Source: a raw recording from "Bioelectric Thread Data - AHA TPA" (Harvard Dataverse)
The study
The authors seed fibrin threads with human iPSC-derived cardiomyocytes (WTC-GCaMP6f line; 5% cardiac fibroblasts in the protocol), intended to carry excitation between pieces of heart tissue, and examine threads made under different conditions, including cell purity.

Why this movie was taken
It is one of a set of microscope videos following threads in culture, in brightfield or calcium fluorescence, with purified or unpurified cardiomyocytes on different days after seeding. This one is unpurified cells, day 3. No stimulation is recorded. Top panel: green GCaMP6f channel in grey; brighter means more calcium or more cells. Bottom panel: same field as smoothed dF/F against each pixel's 10th percentile, damped in dim areas; qualitative only, because the camera is non-linear and motion is not corrected. Consumer camera at 29.97 frames/s, averaged in pairs: 304 frames, 66.7 ms apart, 0-20.22 s, the whole recording. Fixed contrast, gamma 0.7, shrunk from 1920x1080. Scale is unknown and magnification differs between movies. Whole-field shifts may be stage or camera shake. Use of a contraction blocker is not recorded.

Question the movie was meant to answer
Does calcium fluorescence on the thread change over time without recorded stimulation, and if so, where, when and with what spatial and temporal pattern?

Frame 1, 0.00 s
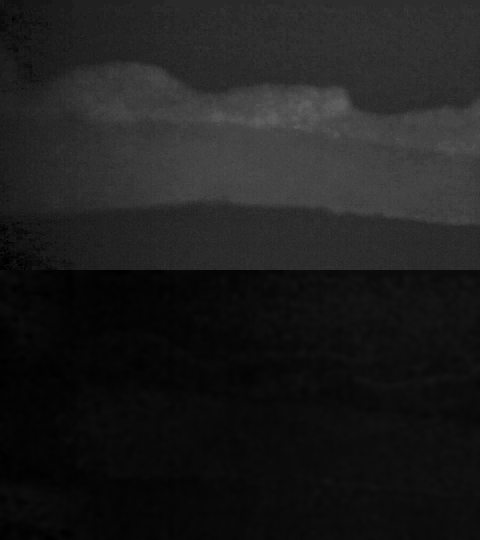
Human iPSC-derived cardiomyocytes, mixed with other cell types because this batch was not purified, sit on a fibrin thread three days after seeding. They form lumpy aggregates along one flank, with rounded, cell-like bright grains in the middle mound. The broad, smoother band beside them is probably the thread itself, its dim glow coming from fibrin autofluorescence, scattered light or a sparse cell layer.

In cardiomyocytes generally, an action potential opens L-type calcium channels, and that entry triggers further release from the sarcoplasmic reticulum. Cytosolic calcium then rises, GCaMP6f brightens and the myofilaments contract, until SERCA and the sodium-calcium exchanger clear the calcium. iPSC-derived cells are immature and often fire on their own, and gap junctions can pass excitation between neighbours. Non-myocytes may interrupt or slow that spread. With no recorded stimulation, the movie asks whether these aggregates fire spontaneously, and whether they do so together, in sequence or independently.

At this moment the cells appear to be at or near resting calcium: the aggregates show only baseline fluorescence, and dF/F is close to zero throughout. Faint lines along the aggregate margin more likely reflect slight displacement than calcium release. One quiet frame cannot distinguish a pause between beats from silent tissue.

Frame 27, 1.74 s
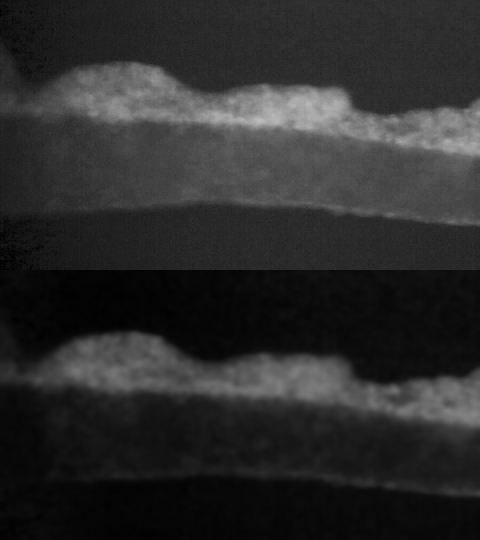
The cardiomyocytes fire spontaneously and nearly together: after about 1.5 s at baseline, calcium is high in all the mounds and the low bridges between them by 1.74 s. The earlier quiet was therefore a pause before activity, not silent tissue. The first faint signal appears around 1.60 s toward the far mound. Interpolating between frames, the far and middle mounds begin to rise first, the near mound follows roughly 15-30 ms behind, and the tissue beyond it is last, about 40-45 ms after the far end. Excitation therefore seems to enter from the far side and sweep the strip, which fits action potentials passing through gap junctions far better than a calcium wave creeping from cell to cell. Non-myocytes are probably too few or too scattered to block it.

Small dim patches between the middle and far mounds may be non-myocytes, slow or weakly responding cells or gaps. The thread's opposite edge also brightens as a thin rim, suggesting active cells there, while its face changes weakly, from sparse cells or scattered light. The mounds' outlines barely move, so contraction is not evident yet.

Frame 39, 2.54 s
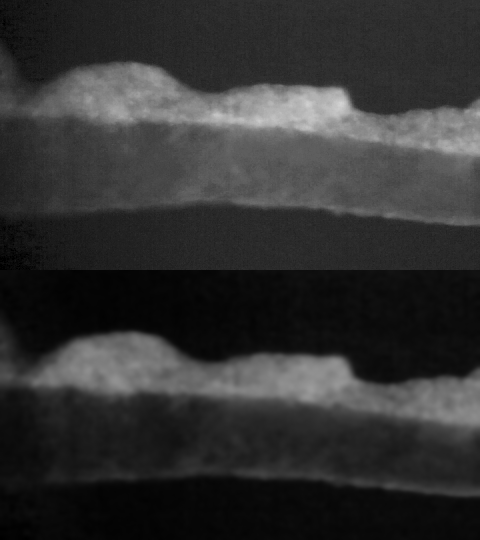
The cardiomyocytes complete the rise of one shared calcium transient and are now clearing it. Fluorescence climbs in all the mounds to a maximum around 2.07 s, roughly 0.45 s after the first faint signal, then falls together, reaching by 2.54 s a level only somewhat above that at 1.74 s. That rise is slow, as expected from immature cells, though it still fits a coupled beat. GCaMP6f itself probably adds little delay, since its half-rise is about 10 ms at 37 °C in vitro (PMC5138832).

The decline probably reflects SERCA and the sodium-calcium exchanger removing calcium, and it remains incomplete. Most of the dim patches between the middle and far mounds fill in by about 2.0 s, so they probably hold late or slow-rising cells rather than gaps. The thread's opposite rim brightens and dims in step, supporting coupled cells there. The aggregates' outlines shift only slightly, so any contraction is small.

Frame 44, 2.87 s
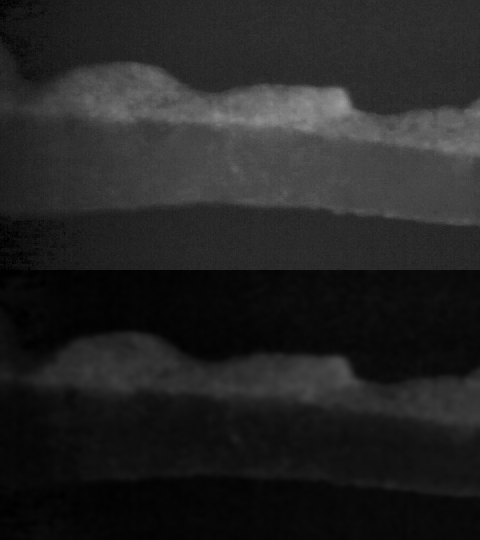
The cardiomyocytes are still clearing the calcium from that beat, and this is the steep part of the recovery. dF/F falls by well over half in most of the strip between 2.54 and 2.87 s, smoothly in all the mounds and bridges, with no second rise. SERCA and sodium-calcium exchange are probably outpacing calcium entry as the membrane repolarises, although GCaMP6f's own decay also shapes the curve. Residual signal in the mounds shows recovery is incomplete about 0.8 s after the peak.

Recovery does not sweep the strip as a single front, but it is uneven. The near and far mounds fall to half their own peak around 2.51 s, the middle mound slightly later, and its far shoulder only around 2.65 s. Those shoulder cells probably repolarise later or clear calcium more slowly than their neighbours.

On the thread's face, a small streak becomes more distinct as its surroundings fade. It may hold a sparse cell clearing calcium slowly, supporting at least some cells there, though reduced glare could also help reveal it. The mound outlines barely move, so relaxation is not evident.

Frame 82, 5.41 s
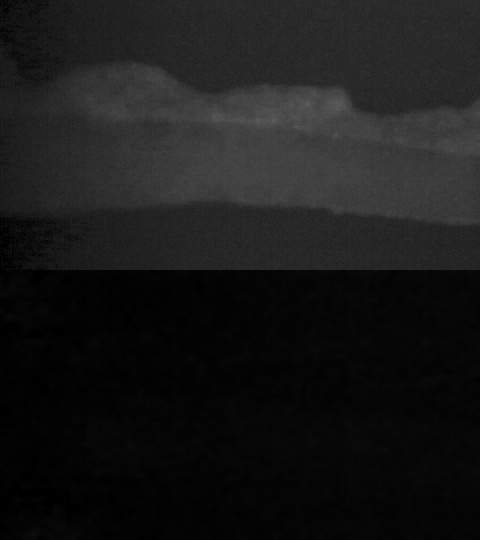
The cardiomyocytes finish clearing calcium from the shared beat and then rest. dF/F falls to a faint residue by 3.27 s, is almost gone by 3.74 s and is flat from about 4.14 to 5.41 s, so the transient lasted roughly 2-2.5 s, with a fast decline and a short, weak tail. The cells' return to baseline argues against sustained calcium overload.

The middle mound recovers last, its far shoulder holding a trace at 3.74 s after the near and far mounds have nearly emptied. The lag remains when each region is scaled to its own peak, so brightness alone does not explain it; its cells probably repolarise later or clear calcium more slowly. The streak on the thread's face fades too, which fits a calcium signal from a sparse cell better than unmasking by reduced glare.

No second beat has begun about 3.8 s after the first upstroke. Immature pacemaking, perhaps slowed by non-myocytes loading the network, could explain the long pause, but one beat cannot establish a rhythm.

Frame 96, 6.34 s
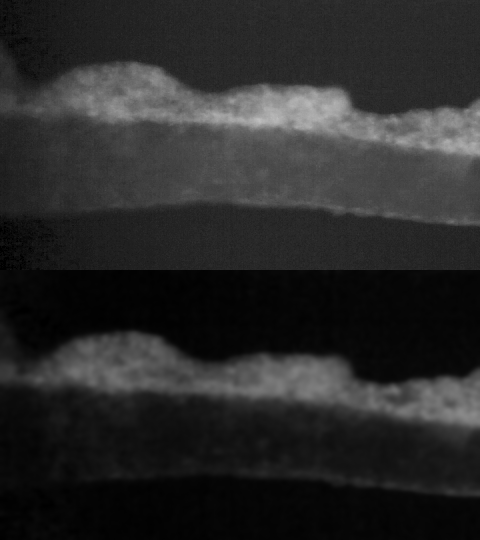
The cardiomyocytes start a second spontaneous beat after resting at baseline until about 6.1 s. It comes 4.6 s after the first, or about 13 beats per minute if it repeats. No calcium ramp is visible during the pause, so whatever slow depolarisation brings the pacemaking cells to threshold leaves no trace here.

At 6.21 s dF/F is barely above baseline, most clearly in the far mound and less in the middle one; by 6.34 s all the mounds, the bridges and the opposite rim are bright. The near mound starts about 30 ms after the far one, interpolated between frames, and the middle mound lies between them. Beat 1 showed the same order, so both beats probably enter from the far side, from a pacemaker there or just out of view. A strip-wide rise this fast again favours electrical spread through gap junctions over a slow calcium wave.

The same patches between the middle and far mounds are dim again early in the rise, supporting late or slow-rising cells there. Outlines barely move.

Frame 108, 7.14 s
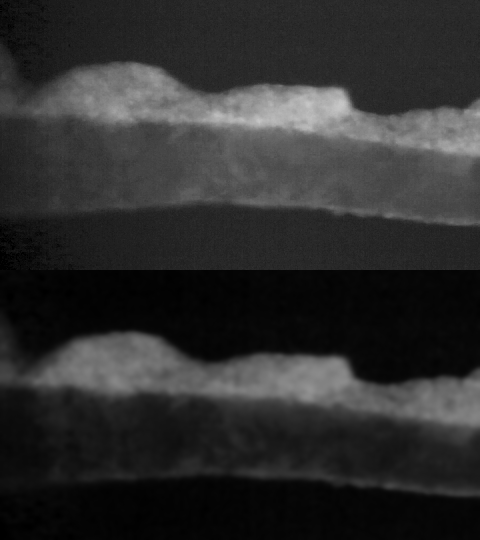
The cardiomyocytes complete a second shared calcium transient and are already well into clearing it. dF/F rises together in all the mounds to a maximum around 6.6-6.7 s, then falls steeply to somewhat above its 6.34 s level by 7.14 s. The first beat had a similar time course, so this slow rise and fast recovery look like a repeatable property of the coupled tissue.

The near and middle mounds both clip the display at the peak, so which releases more calcium cannot be judged. By 7.14 s the near mound has fallen below the middle one, supporting faster clearance or earlier repolarisation there. A rounded patch and thin streaks on the thread's face brighten and fade with the beat, strengthening the case for sparse coupled cells there.

The middle mound's far shoulder looks sharper and more angular at 7.14 s because its cells hold calcium longest and stand out as the rest fades. The tissue's net displacement through the beat is too small to separate from its changing brightness, so contraction is still not evident.

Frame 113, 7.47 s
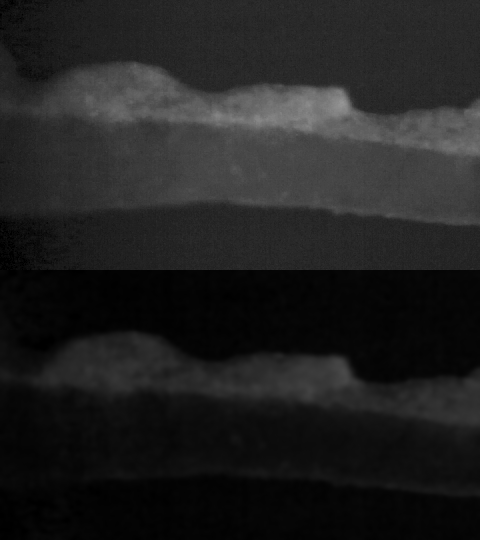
The cardiomyocytes are in the steep recovery phase of their second beat, repeating the first one closely. dF/F falls by well over half in most of the strip between 7.14 and 7.47 s, smoothly in every mound and bridge and along the opposite rim, with no secondary rise. The same phase came about 4.6 s earlier, so removal by SERCA and sodium-calcium exchange probably follows a consistent repolarisation, although GCaMP6f's own decay limits how finely this can be judged.

The near mound again empties ahead of the middle one. Seeing this in both beats, also when each region is scaled to its own peak, favours a lasting regional difference in action potential duration or calcium handling.

The small streak on the thread's face again stands out as its surroundings fade, consistent with a slower-clearing cell there. The middle mound's far shoulder stays bright and angular because its cells still hold more calcium than their neighbours; no relaxation movement is visible.

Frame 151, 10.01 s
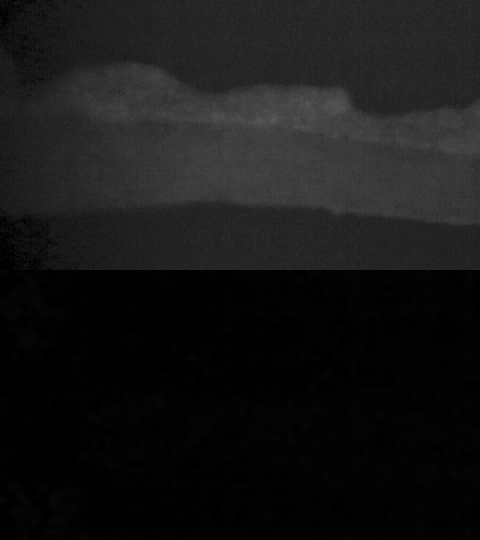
The cardiomyocytes finish clearing calcium from the second beat and rest again. dF/F drops to a weak residue by 7.87 s, leaves only a trace at 8.34 s and is flat from about 8.74 to 10.01 s. These stages fall about 4.6 s after those of the first beat, so repolarisation and calcium removal appear repeatable, with no sign of calcium building up between beats.

The middle mound's far shoulder again holds the last trace, at 8.34 s, as after the first beat, supporting locally slower clearance or later repolarisation. The streak on the thread's face fades with the rest.

Once calcium is back at baseline, the shoulder's outline lies where it did in the earlier rests, so its sharpening during recovery leaves no lasting shift and need not involve contraction.

No local releases or third beat appear by 10.01 s, about 3.8 s after the second upstroke. If the interval repeats, the next beat is due near 10.7-11 s, so this pause is not yet unusual.

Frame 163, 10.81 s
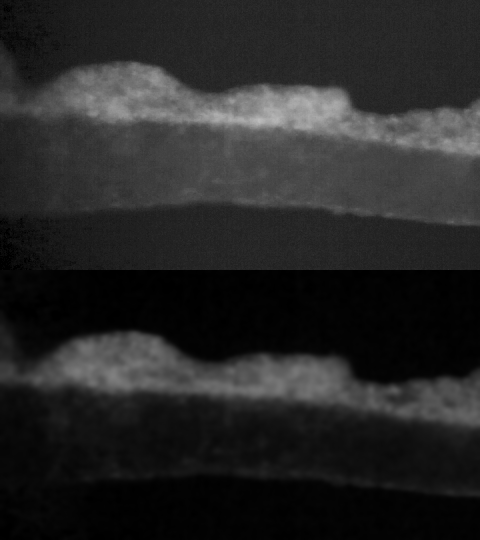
The cardiomyocytes start a third spontaneous beat, close to when the earlier interval predicted. They rest at baseline through 10.61 s, show the faintest rise at 10.68 s, and by 10.81 s calcium is high in all the mounds, the bridges and the opposite rim. The same faint onset came at 6.21 s, so the interval is about 4.5 s, again roughly 13 beats per minute. Two similar intervals point to slow, fairly regular pacemaking in the network, although three beats are still few.

This time the order is different: the near and middle mounds start together and the far mound follows about 20 ms later, interpolated between frames. The first two beats ran the other way. The leading site has therefore probably moved to the near or middle part of the strip, as if at least two groups of pacemaking cells compete to fire first. The spread is again far too fast for a creeping calcium wave and favours gap-junction coupling.

The patches between the middle and far mounds lag for a third time, so their cells probably rise late or slowly on every beat. The mound outlines barely move, so contraction is still not evident.

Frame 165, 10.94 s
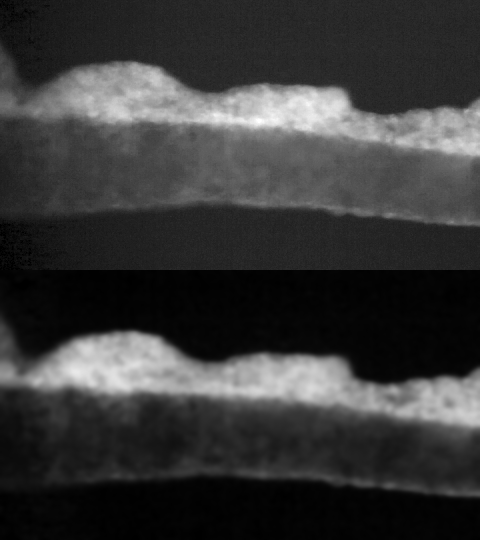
The cardiomyocytes are still in the upstroke of their third beat. dF/F roughly doubles in 0.13 s in all the mounds and bridges, climbing steadily with no plateau, so calcium is probably still entering through L-type channels and leaving the sarcoplasmic reticulum. GCaMP6f's binding lag may add slightly to the rise, which has now lasted about 0.26 s from the first faint signal.

The far mound still trails the near and middle ones, as expected if this beat began in their part of the strip and reached the far side about 20 ms later. The near and middle mounds climb almost together, so the near mound's slightly higher dF/F does not by itself mark it as the pacemaker site.

The dim patches between the middle and far mounds brighten but still trail their neighbours, consistent with weak or slow-rising cells. The thread's opposite rim and patches on its face brighten in step, from coupled cells or, on the face, partly scattered light. The mound outlines hold still, so contraction remains undetected.

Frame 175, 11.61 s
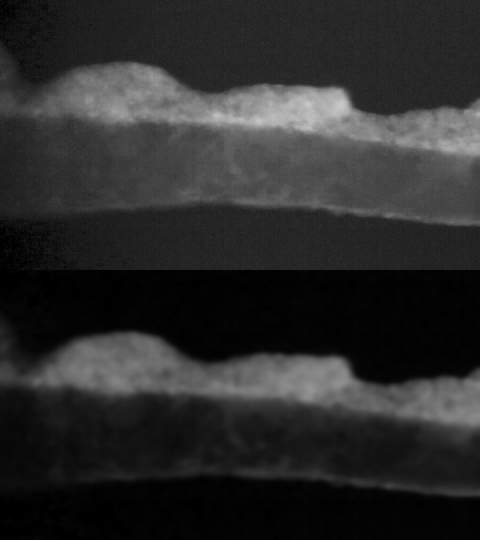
The cardiomyocytes finish the upstroke of the third beat and are already well into clearing calcium. dF/F peaks in all the mounds and bridges around 11.1 s, about 0.45 s after the first faint signal, then falls to roughly half the peak or less by 11.61 s. That matches the second beat closely, even though excitation entered from a different part of the strip, so release and removal, probably by SERCA and sodium-calcium exchange, seem to repeat reliably.

The near and middle mounds both reach the display's ceiling, so their peaks cannot be ranked, but the near mound then drops below the middle one, supporting a lasting regional difference in calcium handling or repolarisation. The lagging patches toward the far mound mostly fill in near the peak. On the thread's face, a rounded patch fades with the beat while the streak stands out, as expected from a slower-clearing cell.

The middle mound's far shoulder looks rounder during the rise and sharper in recovery. Its outer cells are dim early and hold calcium longest, which explains the change without any contraction.

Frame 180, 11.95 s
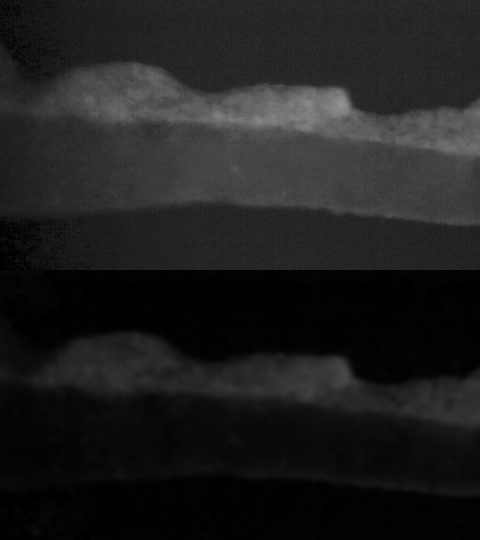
The cardiomyocytes pass through the steep recovery of their third beat. dF/F falls by well over half in most of the strip in 0.34 s, smoothly in all the mounds, the bridges and the opposite rim, with no pause or second rise. The same phase came about 4.5 s earlier in the second beat and 9.1 s earlier in the first, so repolarisation and calcium removal by SERCA and sodium-calcium exchange probably follow nearly the same course each time. No early or late release interrupts any of the three declines.

The near mound again empties slightly ahead of the middle one, falling to half its peak at about 11.56 s against 11.62 s, with the middle mound's far shoulder last at 11.71 s. That sequence held in beats one and two, when excitation ran the other way along the strip. It therefore reflects a local difference in action potential duration or clearance rather than when each region was excited.

On the thread's face, the long streak fades first and leaves a compact spot that dims more slowly, perhaps one slow-clearing cell or cell body. The middle mound's shoulder stays angular while it holds more calcium, and no relaxation is visible.

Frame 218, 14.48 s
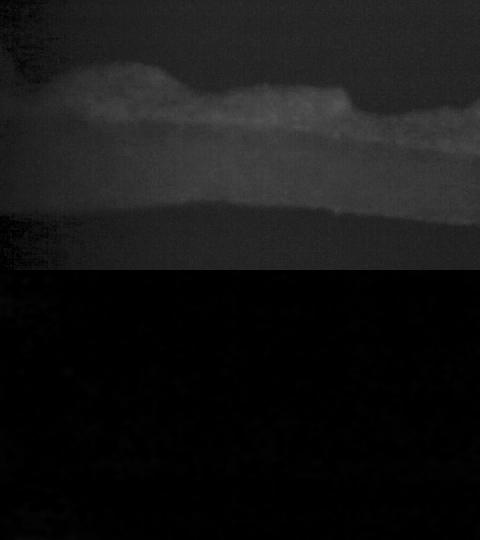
The cardiomyocytes finish clearing calcium from the third beat and return to rest. dF/F fades to a weak residue by 12.35 s, survives only as a trace at 12.81 s and is flat from 13.21 to 14.48 s. From the first faint rise at 10.68 s, this transient lasted about 2.1-2.5 s, like the others. Each beat therefore probably ends with calcium removal well completed, leaving more than a second of rest and no visible build-up in the cytosol.

The last trace again sits in the middle mound's far shoulder, as after both earlier beats, and it does so whichever end of the strip led. A lasting local delay in repolarisation or clearance is therefore likely. The shoulder's resting outline matches the earlier rests, so nothing suggests that the tissue has shifted or stayed contracted.

No local release or extra beat interrupts the pause. A fourth beat would be due near 15.2 s if the roughly 4.5 s interval holds.

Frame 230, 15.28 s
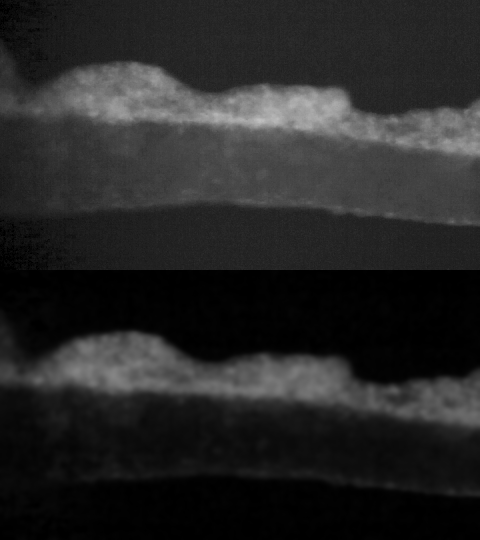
The cardiomyocytes fire a fourth spontaneous beat almost exactly when predicted. They stay at resting calcium through 15.01 s, show a barely detectable rise at 15.15 s, and by 15.28 s calcium is high in all the mounds, the bridges and the opposite rim. The third interval is therefore again about 4.5 s, which strengthens the case for slow, regular pacemaking in a coupled network. Independent clusters would be unlikely to stay this closely aligned.

The near and middle mounds lead again, as in the third beat, and the far mound follows about 20 ms later. Because this lag holds when each region is scaled to its own peak, it reflects timing rather than a larger response. The site that took over in the third beat has therefore probably kept control, with excitation running toward the far side. The patches toward the far mound lag for a fourth time.

The middle mound's shoulder, squared at rest, looks rounder in this upstroke, as in the third beat, because its outermost cells are still dim; its shape is not evidence for contraction.

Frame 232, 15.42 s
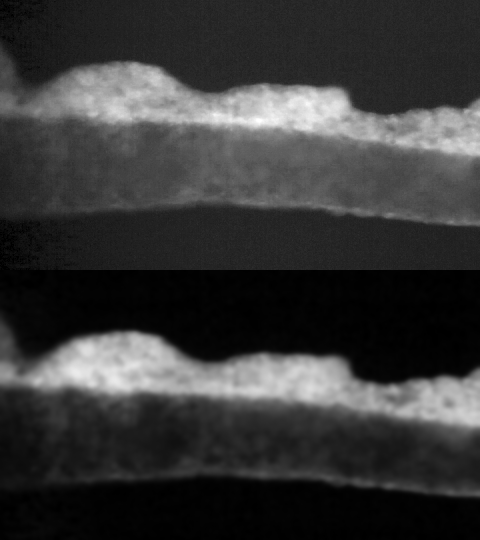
The cardiomyocytes are still in the upstroke of their fourth beat, with calcium release outpacing removal throughout the coupled strip. dF/F roughly doubles in 0.13 s in all the mounds and bridges, in two similar steps with no plateau, much like the third beat at this stage. L-type entry and sarcoplasmic reticulum release are probably continuing, with GCaMP6f's binding lag adding slightly to the visible rise.

The near mound is slightly brighter in dF/F than the middle one, while the far mound still trails both. This fits the order of this beat, with the near and middle stretch excited together and the far side about 20 ms later.

The patches toward the far mound brighten but still trail, and one small spot within that mound stays distinctly dim; it may be a non-myocyte, a weakly responding cell or a gap. The opposite rim rises in step. The mounds hold their outlines apart from slight sharpening at the middle shoulder, so contraction is still not evident.

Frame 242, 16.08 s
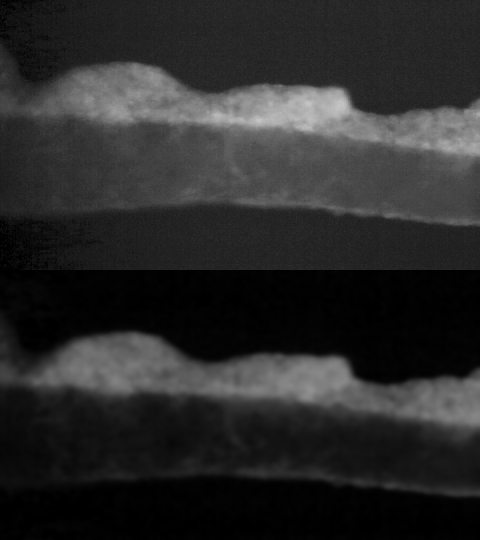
The cardiomyocytes complete the fourth upstroke and move into recovery, as calcium removal overtakes entry and release. dF/F peaks in all the mounds and bridges around 15.55-15.6 s, a little over 0.4 s after the first faint signal, then falls without a second rise to roughly half by 16.08 s. The third beat reached these stages about 4.5 s earlier, so the action potential and the work of SERCA and sodium-calcium exchange probably repeat closely.

The near and middle mounds again clip the display near the peak, so their calcium release cannot be ranked, but the near mound drops slightly below the middle one afterwards. Its earlier recovery looks like a lasting regional property. The lagging patches toward the far mound mostly fill in, but the small dim spot within that mound remains visible past the peak, favouring a weak responder, a non-myocyte or a gap over a late cell. On the thread's face, the slow spot in the streak outlasts its surroundings again.

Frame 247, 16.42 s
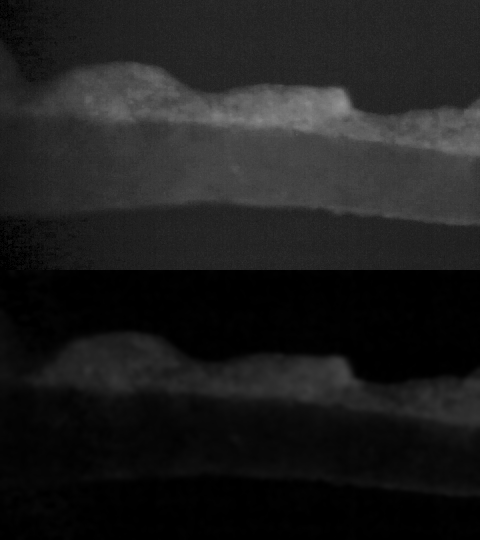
The cardiomyocytes are in the steep recovery of their fourth beat, removing calcium faster than it enters or is released. dF/F falls by well over half in most of the strip in 0.34 s, smoothly in all the mounds, the bridges and the opposite rim, with no second rise. The third beat reached this phase about 4.5 s earlier, so four declines now run nearly alike, and no afterdepolarisation-like calcium release is visible in any of them.

The near mound again ends slightly below the middle one, whose far shoulder keeps the most signal. The patch next to the far mound that was dim early in the rise now matches its neighbours, so it rises slowly and clears slowly, as late or sluggish cells would. A different stretch of the bridge, closer to the middle mound, and the small spot within the far mound stay dimmer than their surroundings, which favours weak responders or non-myocytes there.

On the thread's face, the streak shrinks again to a compact, slow-fading spot, consistent with one slow-clearing cell. The mounds keep their outlines, so relaxation is not visible.

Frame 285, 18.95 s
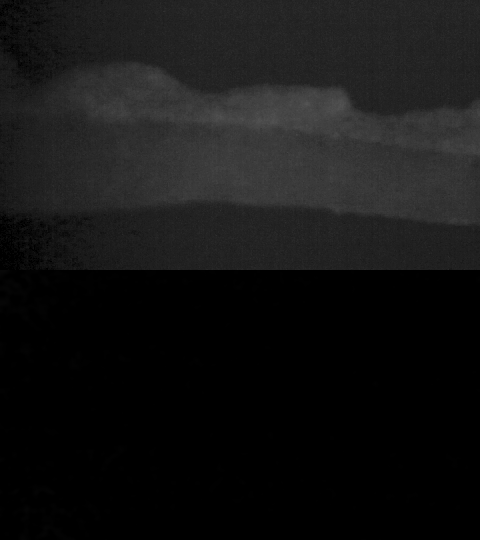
The cardiomyocytes finish clearing calcium from the fourth beat and rest again. dF/F is a weak residue by 16.82 s, a bare trace at 17.28 s and flat from about 17.68 to 18.95 s, so this transient also lasted roughly 2.1-2.5 s from its first faint rise. The cells show no obvious build-up of resting calcium over four beats; removal by SERCA, the sodium-calcium exchanger or both probably balances entry and release on each cycle. A small build-up would be missed, because resting fluorescence drifts slowly down in the mounds and the empty background alike, as bleaching or camera drift would cause.

The middle mound keeps the most residue at 16.82 s, and its far shoulder holds the last trace, as after the three earlier beats. Delayed repolarisation or slower clearance remains likely there. The slow spot on the thread's face fades too.

No local release or extra beat interrupts the pause. If pacemaking keeps its interval of about 4.5 s, a fifth beat should begin near 19.6-19.7 s.

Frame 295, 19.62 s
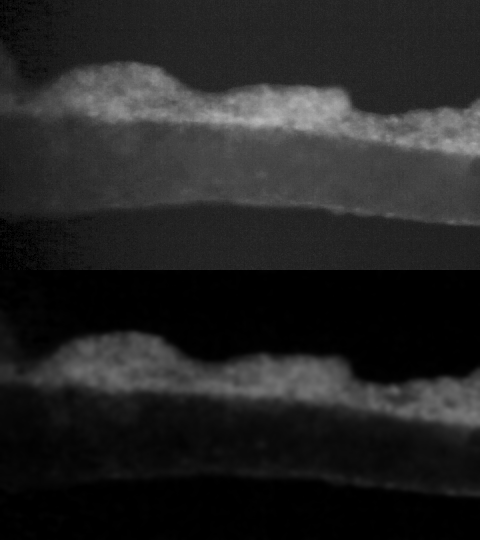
The cardiomyocytes fire a fifth spontaneous beat. They stay essentially at resting calcium until 19.49 s, when a first faint trace appears in the far mound, and by 19.62 s calcium is high in all the mounds, the bridges and the opposite rim. Measured at half-rise, this interval is about 4.35 s, so the upstroke comes about 0.1 s earlier than expected. Four similar intervals support slow, regular pacemaking in a coupled network.

The order has switched back: the far and middle mounds lead and the near mound follows roughly 15-30 ms later, interpolated between frames, as in the first two beats. The third and fourth beats ran the other way. The leading site therefore moves between at least two places, and the slightly early beat may mean that far-side cells reached threshold first this time, though a difference this small could be normal jitter.

The patches between the middle and far mounds, and the small spot within the far mound, are dim again early in the rise, fitting the same slow or weak responders. The mound outlines barely move, so contraction is still not evident.

